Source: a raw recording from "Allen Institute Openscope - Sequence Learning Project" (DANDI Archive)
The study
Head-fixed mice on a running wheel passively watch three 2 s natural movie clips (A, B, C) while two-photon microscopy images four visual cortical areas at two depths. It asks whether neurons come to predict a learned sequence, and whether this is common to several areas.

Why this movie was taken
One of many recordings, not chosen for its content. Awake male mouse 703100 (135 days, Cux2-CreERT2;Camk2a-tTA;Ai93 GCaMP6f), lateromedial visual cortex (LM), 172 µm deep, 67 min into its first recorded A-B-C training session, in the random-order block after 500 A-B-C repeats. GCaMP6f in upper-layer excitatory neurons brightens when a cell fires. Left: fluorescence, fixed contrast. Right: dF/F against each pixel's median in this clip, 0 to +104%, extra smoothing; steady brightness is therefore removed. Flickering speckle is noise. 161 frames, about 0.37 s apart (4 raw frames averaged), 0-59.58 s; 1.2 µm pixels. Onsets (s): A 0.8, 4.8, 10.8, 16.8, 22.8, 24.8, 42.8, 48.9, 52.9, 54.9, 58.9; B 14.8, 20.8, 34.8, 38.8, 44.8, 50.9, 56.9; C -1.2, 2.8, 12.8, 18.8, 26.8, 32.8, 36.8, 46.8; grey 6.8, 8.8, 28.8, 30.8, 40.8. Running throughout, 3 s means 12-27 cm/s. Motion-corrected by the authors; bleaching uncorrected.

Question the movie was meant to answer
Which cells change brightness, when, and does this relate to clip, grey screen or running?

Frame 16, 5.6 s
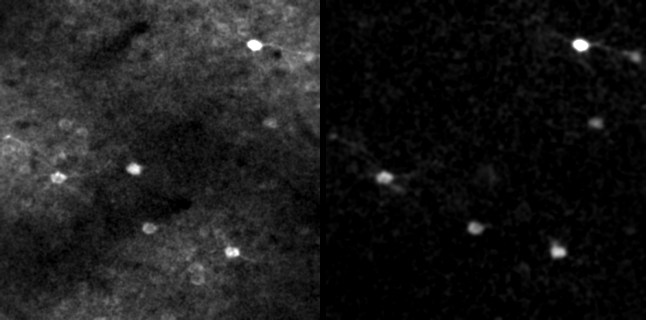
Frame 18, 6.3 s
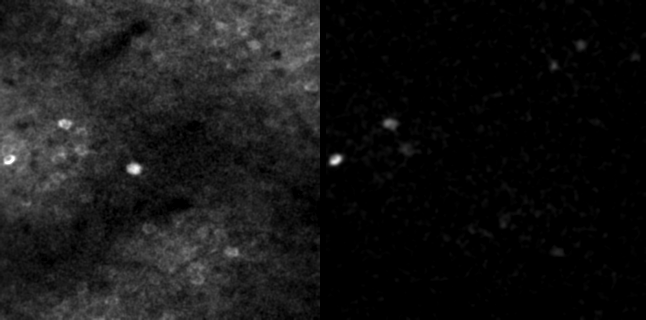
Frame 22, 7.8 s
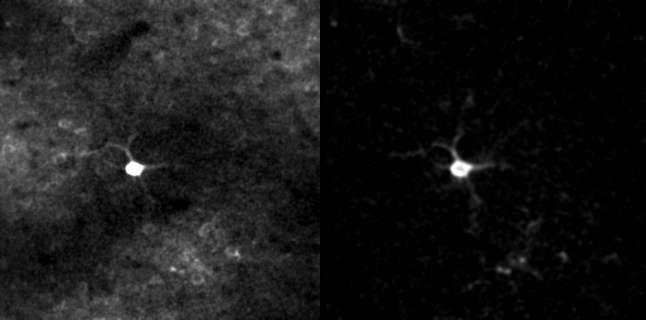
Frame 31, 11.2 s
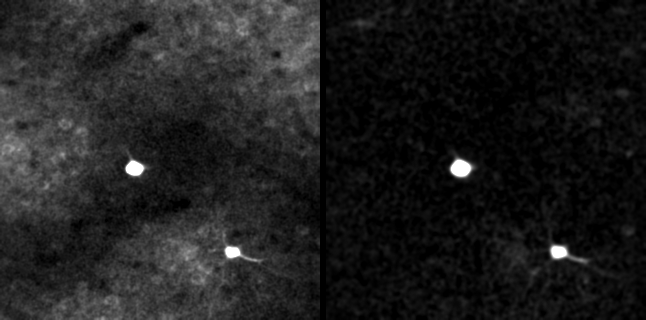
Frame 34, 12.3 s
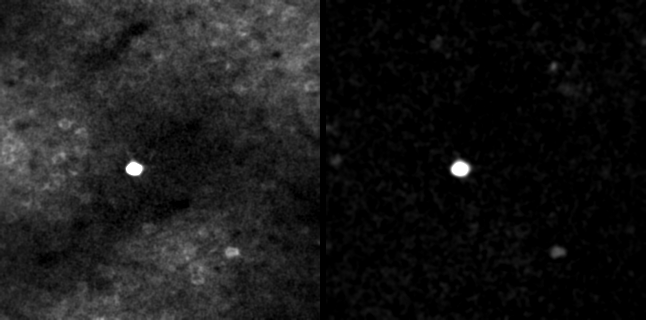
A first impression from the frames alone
Two neurons tuned to the same moment of A appear to trade strength between trials, giving two versions of the A response. The upper-right cell is intense at 1.5, 5.6, 43.6-43.9, 49.5 and 59.6 s while its right-hand partner is faint, moderate or absent. The right-hand cell dominates at 17.5, 23.8 and 55.9 s, when the upper-right cell is weak or not visible. The upper-right mode mostly follows C or grey, and the right-hand mode follows B or A, but A at 58.9 s follows B in the upper-right mode and the modes also come in runs. Candidates are a gaze shift moving a feature between receptive fields, mutual inhibition through interneurons, or carry-over from the preceding images. Shared arousal would scale both cells together, so it fits poorly. Not every trial is clear-cut, since both fire at 5.6 s and probably at 25.3 s.

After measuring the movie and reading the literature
Two neurons trade strength across repeats of clip
In one minute of recording from one mouse's visual cortex, two cells about 96 µm apart that respond to the same moment of one film clip were strong on different repeats of it, and the cause, possibly the preceding clip or where the eye was pointing, could not be settled.

Eye position and the rest of the session are not in this clip, so the cause of this finding is untested. What is seen is one pair of cells.

Clip A was shown eleven times. Two upper-layer excitatory neurons in LM, 96 µm apart, peaked in the same frame in 11 of 11 trials, and neither exceeded 0.2 dF/F outside A. The upper-right cell ranged from 0.12 to 1.10 and the lower from 0.11 to 1.46, and strong responses of one went with weak responses of the other: r=-0.90. Of 28 pairs among eight A-selective cells this is the most negative, and a shuffle that takes the most negative pair each time gives p=0.002, or 0.009 without the clipped last trial. Within either mode alone no trade is demonstrated. Saturation, neuropil, speed, frame phase and focus do not account for it. Frame averaging acts on both cells alike, but a 60 s excerpt may have caught an unusual stretch.

The preceding stimulus sorts 10 of 11 trials: the upper cell leads after C or grey, the lower mostly after B or A. This grouping was chosen on the same trials. Allowing for that choice, p=0.075; an ungrouped four-predecessor test gives 0.033. So history is a lead rather than a result. Shuffling trials within each predecessor leaves the trade at p=0.055, so a second factor such as gaze is neither shown nor excluded. Learned expectation fits badly, as grey→A was untrained yet resembles trained C→A. Inhibition cannot be told from opposed common input.

'Two versions of the A response' is wider than the data. None of 21 other A-active cells reaches |r|>0.7 with the balance, and 27 other cells' population vectors do not separate (p=0.33). Against a strictly two-cell view, two small peaks beyond the pair pass a field-wide test (p=0.01), apparently on the upper cell's own process, and two other cells lean weakly to one side each.

It repeated in 0 of 5 other movies, mostly for want of selective cells. In the same field eight days later both somata are out of plane, and doubtful candidate spots show neither the trade (r=+0.10) nor the predecessor effect.

Nearest opened paper: similarly tuned V1 cells active on different trials but nearly independent (PMC7018721). What is left is one strongly opposed pair in LM, a case of known history- or gaze-linked variability. The decisive test is every A in the session against predecessor and eye position.

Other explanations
1. Gaze shift between receptive fields: about 33%. For: opposite signs, and the exception at 58.9 s. Against: no clear third follower, but few A cells. A weak relation of tiny (≤0.05 px) residual image shift to the balance (rho -0.57) is too small to create it and does not measure gaze. Untested: no eye data.
2. Independent variability plus choosing the most striking pair: about 18%. For: one pair, 11 trials, no repeat. Against: max-of-28-pairs p=0.002 or 0.009.
3. Mutual inhibition: about 10%. For: the sum is steadier than either cell (CV 0.17 v 0.55 and 0.72), which is largely a restatement of the anticorrelation. Against: correlation cannot distinguish it from opposed common input.
4. Learned expectation (C→A trained; A→A, B→A not): about 4%. Against: grey→A was also untrained but is U-mode in 2 of 2.
5. Poor: shared arousal (opposite sign); running speed (rho -0.03), sampling phase (0.12); focus (in-plane similarity v balance rho 0.05; pre-A baselines rho about -0.2).

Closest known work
Nearest: PMC7018721 (opened passages): mouse V1, natural images; cells with overlapping filters are active on different trials, with noise correlations near zero. Same: similarly tuned cells are strong on different trials. Left as new: one strongly opposed pair in LM on a movie moment.
PMC2785877 (opened passages): cat V1; responses carry as much information about the preceding stimulus as the current one, only partly by adaptation. Same: history changes the response to an identical stimulus. Differs: 100 ms letters, mainly population decoding.
PMC10849505 (opened passages): mouse V1 L2/3, learned ABCD; sequence-context selectivity and decoding of identical images by context. Differs: no trial-wise trade in passages read.
PMC13738441 (abstract only): marmoset V1; fixational eye movements account for nearly all shared variability beyond the mean. Supports the gaze rival.
PMC8397750 (opened passages): mouse V1 movie responses, fixed in time, gain variable across weeks. Differs: weeks, no opposed pair in passages read.

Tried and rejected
Could processing make it? 4-frame averaging and shrinking act on both cells alike, and the peaks share a frame in all trials. Fixed contrast saturates up to 79% of U's and 42% of R's ROI pixels in the strongest trials, which compresses but cannot create opposition. The dF/F panel was not used for the amplitudes. The 60 s excerpt could have caught a chance stretch: this is not excluded.
Rejected: neuropil choice, focus, speed, phase, time trend, runs.
Against a strictly two-cell view: a field-wide test found 2 peaks beyond U and R (null mean 0.1, p=0.01), at (274,46) and (302,51); they lie along what looks like U's process and correlate with U at 0.71 and 0.62. A nearby A-active blob at (308,57) follows U less (0.47). Cells (241,23) and (231,251) lean to R (0.67) and U (0.63), individually uncorrected. A partial wider pattern is not excluded.
Earlier I cited r=-0.75, p=0.007 after removing predecessor means; the proper within-predecessor permutation is p=0.055.

